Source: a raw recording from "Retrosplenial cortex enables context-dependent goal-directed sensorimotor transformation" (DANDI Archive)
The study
Thirsty head-fixed mice learn to lick for water within 1 s of a 3 ms deflection of one whisker, but only while one of two background noises plays; licking after a tone is always rewarded. The authors ask how context changes the flow of cortical activity from sensation to movement.

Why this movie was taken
It is one of many session recordings, an unselected excerpt. Awake mouse RD043, left dorsal cortex imaged through the cleared skull; GCaMP6f in layer 2/3 excitatory neurons (line inferred), brighter meaning more population calcium. Single cells are not resolved. One dF/F panel: anterior right, lateral up, midline along the bottom; the top right corner is outside the brain. 0 to 29.85 s, 0.15 s per frame (15 raw frames averaged), smoothed, each pixel's 25th percentile subtracted, black -1.4%, white +3.7%. Blood volume and motion are uncorrected. Brown noise (whisker rewarded): whisker deflections at 2.9 and 28.6 s (first licks ~3.3 and ~29.0 s, water); no-stimulus trials at 11.3 and 20.3 s, no lick response. Other movements are not listed. Approximate positions (x from left, y from top, %): whisker S1 (36,42), whisker S2 (34,26), tongue/jaw M1 (74,52), whisker M1/M2 (70,81), retrosplenial (43,90).

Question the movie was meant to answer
Does cortical brightness change around whisker deflections, licking and no-stimulus trials, and if so where and when?

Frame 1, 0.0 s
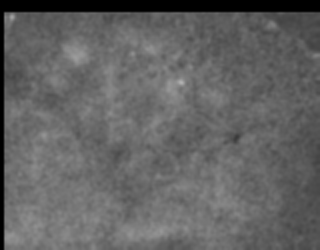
The left dorsal cortex of this awake mouse is already spontaneously active before the trial, 2.9 s before the whisker deflection. GCaMP6f in layer 2/3 excitatory neurons brightens as spiking lets calcium in, so each spot pools many cell bodies and their neuropil, with uncorrected blood volume added. Normally, a whisker deflection reaches whisker S1 and S2 through brainstem and thalamus within tens of milliseconds, and these areas excite whisker motor cortex; tongue/jaw M1 helps drive licking. The brown noise makes the whisker worth a lick, so the experiment asks how context lets a brief sensory volley become movement. At 0.15 s per frame, the order of the first areas will be blurred, while slower licking and reward signals should show well.

Now most of the cortex is moderately raised, on average about 0.7% above its low-activity baseline: whisker S1 and S2 near 1%, tongue/jaw M1 nearer 0.4%, none of them standing out as a focus. Medial cortex, including retrosplenial, is marginally brighter than anterior-lateral cortex, and small patches lie posterior-lateral to S2 and between the sensory and motor areas. These probably reflect ongoing spontaneous activity, though one frame cannot exclude vascular signals. The small dark spot beside tongue/jaw M1 is more likely a vessel than silenced neurons.

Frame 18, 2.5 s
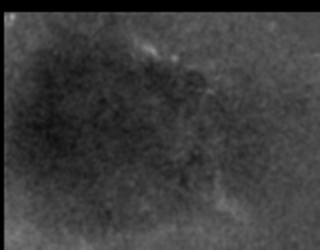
The cortex is fluctuating on its own before any whisker deflection. Whisker S1 and S2 first fade nearly to baseline by 0.8 s. From about 1.2 s, excitatory neurons in a central-medial patch between whisker S1 and whisker motor cortex become more active. At 1.7 s the signal covers much of central and medial cortex, but the medial part drops within 0.15 s as the brain shifts slightly, so only the central patch, which lasts to about 2.0 s, is securely neuronal; by 2.1 s it has mostly faded. The patch probably includes limb or trunk sensorimotor cortex, so a small unlisted movement could be behind it, as could spontaneous recurrent excitation.

By 2.5 s, posterior-lateral cortex, including whisker S1 and S2, has dropped below its low-activity baseline, while the most medial posterior cortex stays brighter. A shared lull in firing is plausible, since GCaMP6f falls within a few hundred milliseconds once spiking stops, but increased blood volume after the earlier activity could add to the dimming. The deflection, 0.4 s away, will therefore reach a depressed sensory baseline, so a rise there must be judged against this trough.

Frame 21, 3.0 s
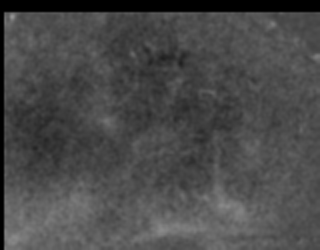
The whisker volley has probably just reached cortex. In the first whole frame after the 2.9 s deflection, excitatory neurons in a small spot just medial-posterior to the centre of whisker S1 become more active by about 0.75%, with a second, weaker focus at S2. Two separate foci fit one whisker driving its own barrel column and the matching S2 site; in a related task such focal S1 and S2 responses appear with a calcium indicator but not with a calcium-insensitive protein (PMC8285666). The response is small and rises from the earlier trough, and brain movement is just beginning at the lateral edge, but movement alone would not pick out these two sites. Whisker motor cortex also brightens, but it already stood out at 2.5 s, so recruitment by S1 is only tentative. Medial posterior cortex rises more broadly.

A frontal patch between tongue/jaw M1 and the anterolateral motor area tells a different story: it appears by 2.7 s, before the deflection, peaks around 2.9 s and then fades. A second patch, probably face sensory cortex anterior to whisker S1, appears with it at 2.7 s and is also strongest at 2.9 s. Together they may reflect a small orofacial movement or spontaneous activity, so the frontal patch is not a whisker-triggered lick command.

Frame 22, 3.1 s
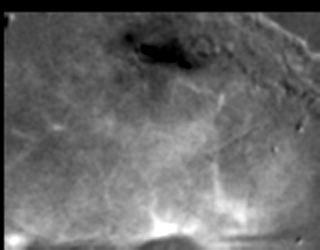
Sensory cortex is now answering the whisker while the mouse starts to move, about 0.2 s before the first lick. The S1 spot reaches its peak, and a central patch that probably includes limb sensorimotor cortex rises by about 2%, consistent with preparation for, or the start of, a body or face movement.

Whisker motor and midline cortex brighten most, but this can no longer be credited to recruitment by S1. The brain has shifted: paired bright and dark edges appear along vessels and the lateral-anterior brain border. In a GFP control mouse in this experiment, whose fluorescence ignores calcium, midline cortex brightens just as strongly and whisker motor cortex about half as much at the same delay, even on a deflection without a lick; in a related task, control mice also show positive midline and frontal signals (PMC8285666). Displacement and blood therefore probably explain the midline peak and much of the whisker motor rise. The central patch exceeds that control, so excitation there is likelier. Tongue/jaw M1 gains under 1%, little more than the control, so lick preparation there is unproven. Displacement also explains the abrupt lateral darkening better than neuronal silencing, because GCaMP6f rarely falls so far in 0.15 s.

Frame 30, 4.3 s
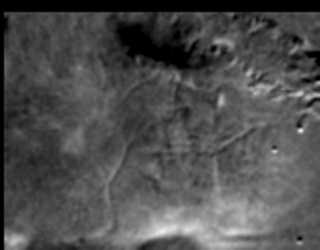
Licking and water arrival engage central cortex rather than prolonging the whisker response. Around the first lick (~3.3 s), excitatory neurons in the central patch, probably limb and trunk sensorimotor cortex, are strongly active. They stay active to 3.9 s with shifting hot spots and a second peak near 3.8 s, then drop within about 0.3 s, a fall fast enough for GCaMP6f after firing stops. Body movement or posture change during licking is a likely driver, but reward and arousal could contribute.

Whisker S1 and S2 dim from 3.3 s and fall below baseline by 3.6 s, so sensory cortex does not hold the volley; reduced firing and rising blood volume could both darken it. Tongue/jaw M1 rises to about 1.2% by 3.5 s, just after the first lick, and declines from there; the rise is modest and partly shared with a GFP control mouse, so lick-related firing is plausible but not isolated. Whisker motor and midline cortex stay bright while the brain remains displaced, as they do in that control, so this is weak evidence of lasting firing. Brain motion intensifies from 3.8 s, rippling the lateral-anterior cortex. Small patches posterior to whisker S1 brighten by 4.3 s, and thin dark branches begin to appear over central cortex, probably the first sign of arteriole dilation about 1 s after its activity.

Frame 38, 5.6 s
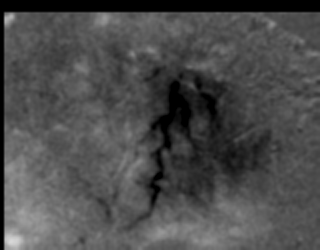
The cortex's blood supply is now probably answering the earlier burst of activity. A branching pial vessel, probably a middle cerebral artery tree, darkens progressively from faint lines to a strong tree by 4.7 s, with branches running toward the midline, and its trunk looks wider by 5.6 s. In other cortical imaging, active neurons and astrocytes dilate arterioles within about 1-2 s, and movement rapidly dilates pial arteries in awake mice through local neural activity (PMC7556878); the extra haemoglobin absorbs GCaMP6f light. The brain partly settles at 4.7 s, shifts again the other way and is nearly still by 5.6 s, yet the tree keeps darkening through these changes, so realignment does not explain it. A GFP control mouse develops a similar dark central zone after a rewarded lick, which also points to blood rather than silenced neurons. The lateral dark patch, by contrast, comes and goes with the shifts, supporting movement.

Cortex between the branches and just medial to tongue/jaw M1 dims further through 5.6 s, so blood volume and falling activity cannot be separated there. A patch beside the artery, medial-anterior to whisker S1, brightens around 5.0-5.4 s and then fades, possibly a brief return of limb or trunk activity. Medial posterior cortex stays raised, while the midline peak weakens. Whisker S1 shows no clear renewed response.

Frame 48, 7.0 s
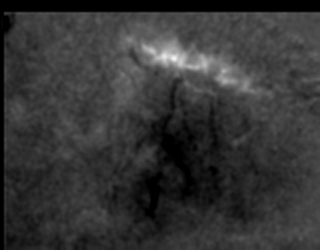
Blood volume now probably moves from the surface arteries into the tissue they feed. The lateral artery trunk is widest and darkest around 5.8 s, then thins through 6.8 s, while central cortex between its medial branches darkens more diffusely. That fits the trunk recovering while downstream vessels stay filled, though falling GCaMP6f could add to the tissue dimming.

Excitatory neurons still fire in brief local bouts. The patch medial-anterior to whisker S1, probably limb or trunk cortex, reactivates and peaks near 6.0 s, then fades by 6.3 s. Activity then appears posterior-lateral to S2, followed by a weak rise between S1 and S2 at 6.6-6.8 s. With no deflection, self-generated whisking or spontaneous activity could drive these.

Medial posterior cortex drops sharply by 5.8 s, but a brain shift at that moment may exaggerate it. At 7.0 s a narrow lateral-anterior band brightens within 0.2 s as vessel outlines change; movement is likelier, although orofacial sensory activity remains possible.

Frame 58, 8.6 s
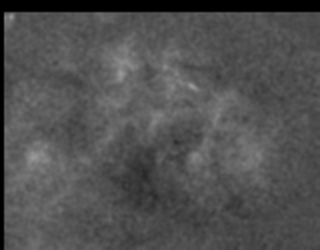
The blood-volume surge is probably clearing, with the arteries leading and the tissue following. The middle cerebral artery tree loses its dark branches, and its trunk fades until it matches surrounding cortex by about 8.4 s, as expected if it narrows and absorbs less GCaMP6f light; a thin anterior side branch stays brighter than its surroundings throughout, perhaps a vessel that is constricted or slightly displaced. Whisker motor cortex is darkest at 7.2-7.4 s, starting with the same brain shift that lit the lateral-anterior band, so displacement as well as blood lies behind it; the area recovers by 8.2-8.6 s. A softer dark zone persists in central-medial cortex, perhaps where blood clears later or firing remains low.

Meanwhile excitatory neurons keep firing locally without a deflection. A posterior patch, probably visual cortex, is strongest at 7.4-7.5 s and persists weakly. Probable limb or trunk cortex brightens briefly at 7.2-7.4 s, then S2 and cortex anterior to it become more active from about 8.1 s. A weak patch at or just medial to tongue/jaw M1 follows at 8.2-8.6 s; self-generated orofacial movement could link these, but haemodynamic recovery also brightens this region. The lateral-anterior band at 7.0 s vanished by 7.4 s, supporting brain movement as its cause.

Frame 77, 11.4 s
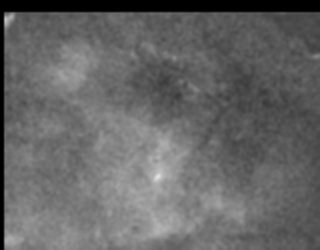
Excitatory neurons in central and medial cortex enter a broad active state without a whisker deflection. Most of the rise comes between 11.1 and 11.4 s, when the signal spreads from the medial border of whisker S1 to near the midline and a patch strengthens at whisker motor cortex. This coincides with the 11.3 s no-stimulus trial, but nothing is delivered to the mouse then, so the match is probably chance. The pattern recalls the 1.2-2.1 s bout, so an unlisted body movement or recurrent excitation is likely. New edge contrast at the borders suggests some brain shift, and the sharp central spot, visible since 10.5 s, is probably vascular.

Earlier, S2 and whisker S1 brighten together around 9.0 s, perhaps from self-generated whisking, and fade by 9.9 s. Tongue/jaw M1 is intermittently active, near 8.9 and 10.2 s and most strongly at 10.8 s, when it rises to about 1% together with posterior-lateral cortex, possibly auditory or lateral visual. No lick response is listed, so small face movements or spontaneous activity could drive it. It falls back by 11.1 s and stays low at the trial. The posterior-lateral patch declines only slowly. The central-medial dark zone weakens gradually before the new rise, as clearing blood would predict, though returning activity could also contribute.

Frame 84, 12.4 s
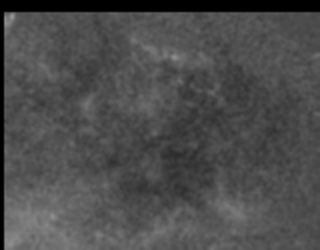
The broad central-medial active state ends without developing into a lick-related pattern. From 11.4 to 12.0 s the signal falls from the medial border of whisker S1 toward the midline, a speed that fits excitatory neurons stopping firing and GCaMP6f calcium clearing. Central cortex then stays dark to 12.4 s. Delayed blood inflow could deepen this, but the lateral arterial trunk does not darken as it did after licking, so reduced firing probably dominates.

The decline is uneven: whisker motor cortex and medial posterior cortex, including retrosplenial, stay relatively raised, perhaps through continuing local activity. Posterior-lateral cortex breaks into brief small spots at 11.6 s, then falls dark by 12.0 s; a weak rise near S2 at 12.2 s is similarly short-lived. Tongue/jaw M1 remains dim throughout the second after the no-stimulus trial, consistent with no lick. The sharp central spot fades along with its surroundings, so focal neuronal activity is now more plausible than I suggested, although a vessel change remains possible.

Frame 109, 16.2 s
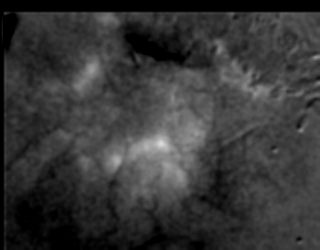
The mouse probably makes an unlisted body movement, engaging central cortex without a whisker deflection. Before that, excitatory neurons fire in passing bouts: at 13.1 s a patch at or just anterior to whisker S1 brightens with whisker motor cortex, as self-generated whisking could produce. By 13.7 s the rise is broader, with a peak in probable visual cortex, and by 14.4 s it evens out.

At 15.0 s the brain shifts strongly, outlining pial vessels, then largely realigns by 15.6 s and shifts again by 16.2 s. Probable limb and trunk cortex is modestly raised at 15.0 s, only a small spot at 15.6 s, then strongly active at 16.2 s, alongside a patch near S2. Its resemblance to the licking response favours body movement over reward as that response's main driver. The lateral dark patch returns with both shifts, again indicating movement. Medial posterior cortex, including retrosplenial, stays dark even at 15.6 s, so reduced firing or added blood probably contributes. The dark diagonal through whisker S1 then may be a dilated vessel.

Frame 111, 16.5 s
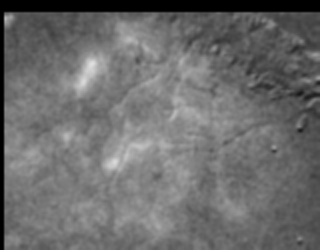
The movement-like active state spreads across cortex rather than ending. Excitatory neurons in probable limb and trunk cortex remain active in a narrower band at 16.4 s, when vessel edges nearly vanish, so this band and the patch just posterior to S2 are probably neuronal. By 16.5 s limb cortex still holds at about 1.5%, but most of the cortex has risen around it: whisker S1, S2 and tongue/jaw sensory and motor cortex each gain roughly 0.7-0.9% in 0.15 s. The band's anterior part therefore no longer stands out, leaving a focal spot medial to whisker S1 and the patch posterior to S2 as the clearest peaks. Arousal or a larger movement could recruit cortex this broadly. However, vessel edges reverse contrast at 16.5 s, so displacement probably inflates the rise.

Medial posterior cortex regains most of its brightness as the brain realigns at 16.4 s, too fast and broad for blood clearing alone, and the lateral dark patch is gone by 16.5 s. The darkness I attributed to reduced firing or added blood may therefore have been partly movement. Whisker motor cortex jumps by almost 2% in the last 0.15 s, too abruptly for firing alone; some whisking-related activity remains possible. Tongue/jaw M1 rises only with its surroundings.

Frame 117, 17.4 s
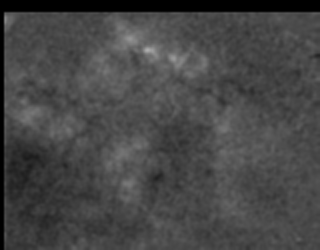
The movement-like active state winds down, first by breaking into local bouts and then across most of the cortex. The patch posterior to S2 fades from 16.6 to 17.0 s, while excitatory neurons posterior to whisker S1 brighten briefly at 16.8 s. Central and anterior cortex stays broadly raised until 17.0 s, then dims over 0.4 s, at a rate compatible with GCaMP6f calcium clearing after firing falls. Probable limb or trunk cortex medial to S1 fires one last weak bout at 17.1-17.2 s, and the whisker motor patch fades too. A darker central zone at 17.4 s, about a second after the earlier activity, could include arriving blood.

Posterior medial cortex darkens again from 16.6 s and stays dark after vessel edges quieten at 17.0 s, so its brightening at 16.5 s was not a lasting recovery and was probably largely displacement. Lateral to S2, a chain of spots persists to 17.4 s; orofacial sensory activity is possible, but its vessel-like outline suggests a vascular contribution.

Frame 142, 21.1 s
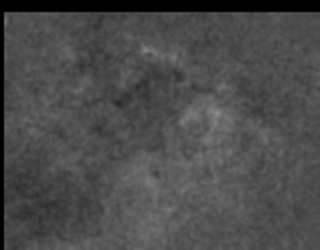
Sensory and frontal cortex activate in repeated bursts without a whisker deflection. At 18.0 s, excitatory neurons in and just medial to tongue/jaw M1 become active together with a lateral patch anterior to S2, probably orofacial sensory cortex, as a self-generated face or tongue movement could produce. By 18.6 s this frontal activity has faded while whisker S1 and much of posterior and central cortex brighten. A brain shift at 18.5 s lights the lateral-anterior edge briefly, a sign that the mouse is moving. All this largely collapses by 19.2 s; tongue/jaw M1 is then darkest, along a vessel-like branch, suggesting delayed blood inflow.

A small patch returns near tongue/jaw M1 at 20.0 s. Whisker S1 and probable limb or trunk cortex start rising by 20.1 s, before the 20.3 s no-stimulus trial, so that trial did not start the burst; spontaneous whisking is a likely driver. By 20.6 s, whisker S1, cortex just anterior to it and a focal frontal spot between the tongue/jaw and whisker motor areas are active. By 21.1 s the burst has faded to an anterior patch at tongue/jaw S1, and a dark line through whisker S1 suggests vessel dilation. Thus neither S1 nor tongue/jaw M1 brightening alone identifies a stimulus or rewarded lick.

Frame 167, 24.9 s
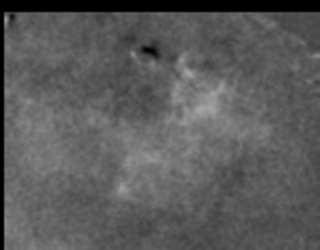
Excitatory neurons in sensory and frontal cortex twice become active together, without a whisker deflection. First, tongue/jaw S1 brightens at 21.3 s, spreading medially. At 21.8-21.9 s a patch just anterior to whisker S1, probably nose or mouth S1, then reaches over 3% with the frontal spot between tongue/jaw and whisker motor cortex; the brain shifts straight afterwards, flashing the lateral edge at 22.1 s. By 22.4 s both have faded, leaving probable limb or trunk cortex and visual cortex active. The pair returns weakly at 23.1 s, while whisker S1 and central-posterior cortex are dark; the sensory patch is strong by 23.7 s and the frontal spot peaks just after, at 23.9 s. This recurring pairing suggests linked sensorimotor circuits, probably engaged by self-generated face movement, although a shared spontaneous drive is possible.

Posterior, probably visual, cortex follows again from 24.0 s, and central cortex soon after. A brain shift at 24.3 s produces the intense lateral band, so the mouse probably moves its body. Both patches are strongest at 24.5-24.6 s, about 2% or more, when the brain has largely realigned, which makes neuronal activity the better explanation. By 24.9 s they weaken, leaving a patch at tongue/jaw S1.

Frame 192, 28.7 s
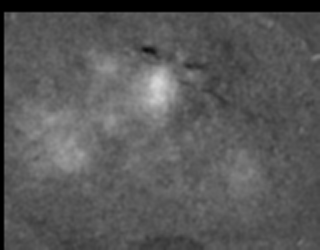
Excitatory neurons in sensory cortex respond to the second whisker deflection on top of activity that was already under way. At 28.7 s, in the first frame after the deflection and before the first lick, S2 and a spot at the medial-posterior edge of whisker S1 both rise by about 1%. They were flat until then, and they match the sites that answered the first deflection, so a whisker volley is the likely cause. The strongest patch, anterior to S1 and probably in face cortex, started by 28.4 s, before the deflection, with probable visual cortex also raised before it. These areas, and a weak frontal patch between the tongue/jaw and whisker motor areas, resemble the earlier undriven sensory-frontal pairing, so the volley lands on probable self-generated movement.

Indeed, a stronger undriven burst occurs at 27.3-27.5 s beside tongue/jaw S1, with visual and frontal cortex. It follows a posterior-lateral lull at 25.5 s, a milder bout in central cortex and whisker S1 at 25.8-26.3 s and near-quiet at 26.7-27.0 s, and is largely gone by 28.1 s. The thin dark vessel branch anterior to face cortex persists through much of this interval, so it does not time any dilation. The dark spots at the lateral edge at 28.7 s mark the start of renewed brain movement.

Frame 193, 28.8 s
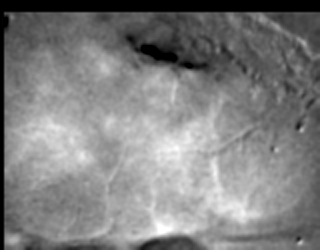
Whisker S1 and S2 reach the peak of their response, about 0.2 s after the deflection and 0.2 s before the first lick. Both foci climb to roughly 2% or more, so the volley is stronger here than after the first deflection, perhaps because it meets an already active cortex instead of a trough. Probable visual cortex strengthens too. The face-cortex patch declines and loses its sharp peak, so it was a brief bout rather than the source of a sustained response.

At the same moment nearly the whole cortex brightens, with whisker motor cortex, a midline zone and probable limb or trunk cortex gaining most. The brain shifts strongly, outlining vessels and deepening the lateral dark patch. The same areas rose at this delay after the first deflection, but so do midline and, more weakly, whisker motor cortex in a GFP control mouse. Repetition therefore cannot prove that the volley recruited motor cortex: displacement probably accounts for the midline rise and part of the whisker motor rise. The central gain, about 2.5%, exceeds the control, and early body or face movement or lick preparation could drive it. Tongue/jaw M1 also gains about 1%, shared with its surroundings, so no separate lick command can be read there yet.

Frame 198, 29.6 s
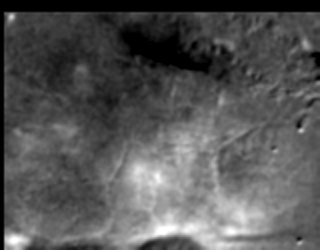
Licking again engages central cortex while the sensory response subsides, repeating the first rewarded trial's sequence. Excitatory neurons in probable limb cortex surge by 28.9 s, peak by about 29.1 s, as the first lick begins (~29.0 s), and decline from 29.3 s. This onset is too early for water consumption to be its trigger, so movement preparation, licking or a posture change is likelier. Vessel edges stay prominent throughout, so displacement alone cannot explain the patch's rise and fall. By 29.6 s the remaining peak lies posterior-medially, perhaps in hindlimb or trunk cortex as posture changes.

Tongue/jaw M1 joins in modestly: it reaches about 2% at 29.0-29.3 s and falls by half before 29.6 s, while tongue/jaw S1 rises and falls with it. It is less bright than limb cortex, but the rise is about twice that of a GFP control mouse and changes while the brain stays displaced, so lick-related firing is plausible. Whisker S1, S2 and probable visual cortex dim progressively from 29.1 s, leaving only small weak patches; falling firing probably leads, with arriving blood possibly deepening it. Whisker motor and midline cortex outlast them, but midline brightness persists in the control too, so lasting displacement may explain much of this. The lateral dark patch widens, indicating continuing brain movement.

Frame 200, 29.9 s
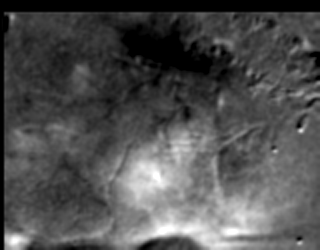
Licking-period activity becomes more concentrated in posterior-medial central cortex instead of simply dying away. Excitatory neurons there, probably in hindlimb or trunk cortex, become more active: two hot spots at 29.6 s merge by 29.9 s into a broader, brighter patch, while cortex anterior-lateral to it stays dimmer than at the lick. A posture change during licking or drinking could drive this, so the decline I described from 29.3 s was partly redistribution. Tongue/jaw M1 has dropped back to about 0.5%, so its rise was brief and centred on lick onset. Whisker S1 and S2 sit below baseline without rebounding. Whisker motor and midline cortex stay raised while the brain remains displaced.

Blood inflow is probably beginning. Thin branches darken between the lateral artery and central cortex at 29.7-29.9 s, about 1 s after the central surge began, the same delay as the first dark branches after the first rewarded trial. Vessel edges keep the same polarity meanwhile, so a new shift is not needed to explain them. The recording ends too early to show whether the branches develop into the full tree. Overall, both rewarded trials share focal S1 and S2 responses, a central rise and a smaller tongue/jaw rise, but concurrent movement and similar undriven bouts prevent assigning the later parts to the whisker alone.

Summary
Excitatory neurons in this mouse's dorsal cortex are rarely silent: local and broad bouts of GCaMP6f signal arise and fade without a deflection (1.2-2.1, 11.1-12.0, 16.2-17.4, 20.1-21.1, 21.3-24.9, 27.2-27.6 s), probably often with self-generated movement. Against this background, both rewarded whisker trials began with focal rises at the same two sites, beside the centre of whisker S1 and at S2 (3.0, 28.7 s), peaking about 0.2 s after the deflection (near 1% and 2%). Central cortex, probably limb and trunk, rose before the first lick and stayed active during licking (to 3.9 s, and still strong at 29.9 s) while S1 and S2 dimmed. Tongue/jaw M1 rose modestly and briefly around lick onset (peaks 3.5 and 29.1 s). Whisker motor and midline cortex also brightened, but strong brain movement began at that moment and a GFP control mouse shows a similar midline rise and a smaller whisker motor rise, so recruitment of motor areas by the volley is not shown. After the first trial, a lateral arterial tree darkened (from 4.3 s, strongest 5.3-5.8 s), then tissue, clearing by about 8.6 s, probably as dilation followed activity.

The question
Yes for sensation, partly for the rest. Brightness changed around both deflections: focal S1 and S2 rises within 0.15 s (3.0, 28.7 s), then a central rise before and during licking (3.1-3.9, 28.8-29.9 s) larger than in the GFP control. Tongue/jaw M1 rose by about 1.2-1.7% around licking against about 0.7-0.9% in the control, suggestive but not secure. The midline rise is no larger than in the control. The no-stimulus trials lacked this sequence but were not flat: central-medial cortex rose at 11.1-11.4 s, and S1 with central cortex from 20.1 s, before the 20.3 s trial. With two whisker trials, uncorrected blood and motion, and 0.15 s sampling, sensation, movement and reward cannot be fully separated. Only brown noise was sampled, so context is untested.

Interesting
1. Probable face cortex anterior to whisker S1 and a frontal spot between tongue/jaw and whisker motor cortex brightened together repeatedly without a deflection (20.6, 21.9, 23.1-23.9 s). Over frames without obvious brain movement they remained correlated (about 0.6) after removing the whole-field average. They may form a linked sensorimotor circuit engaged by face movement. Moderate to high confidence in the pairing here, low in its cause. Test with face video, seed correlations across sessions, and silencing one site.

2. Tongue/jaw M1 rose and fell around lick onset (3.1-4.2, 28.8-29.6 s), while the most intense signal was in probable limb cortex. Layer 2/3 tongue/jaw firing may be brief or sparse, or motion and blood may supply part of the rise. Moderate confidence in the rise, low in a purely neuronal origin. Test with haemodynamic correction, lick-aligned averages in GCaMP6f and GFP mice, and electrode recordings.

3. The arterial tree darkened strongly after the first licking bout (4.3-5.8 s) and dark branches began to form after the second (29.7 s), but not after the undriven central-medial bout (12.4 s). A GFP control mouse showed similar darkening about 1.4 s after a deflection without lick or water, but with brain movement, so movement or arousal may matter more than reward. Moderate confidence in the difference, low in its cause. Test with vessel-diameter imaging, pupil tracking, and licking with and without reward.

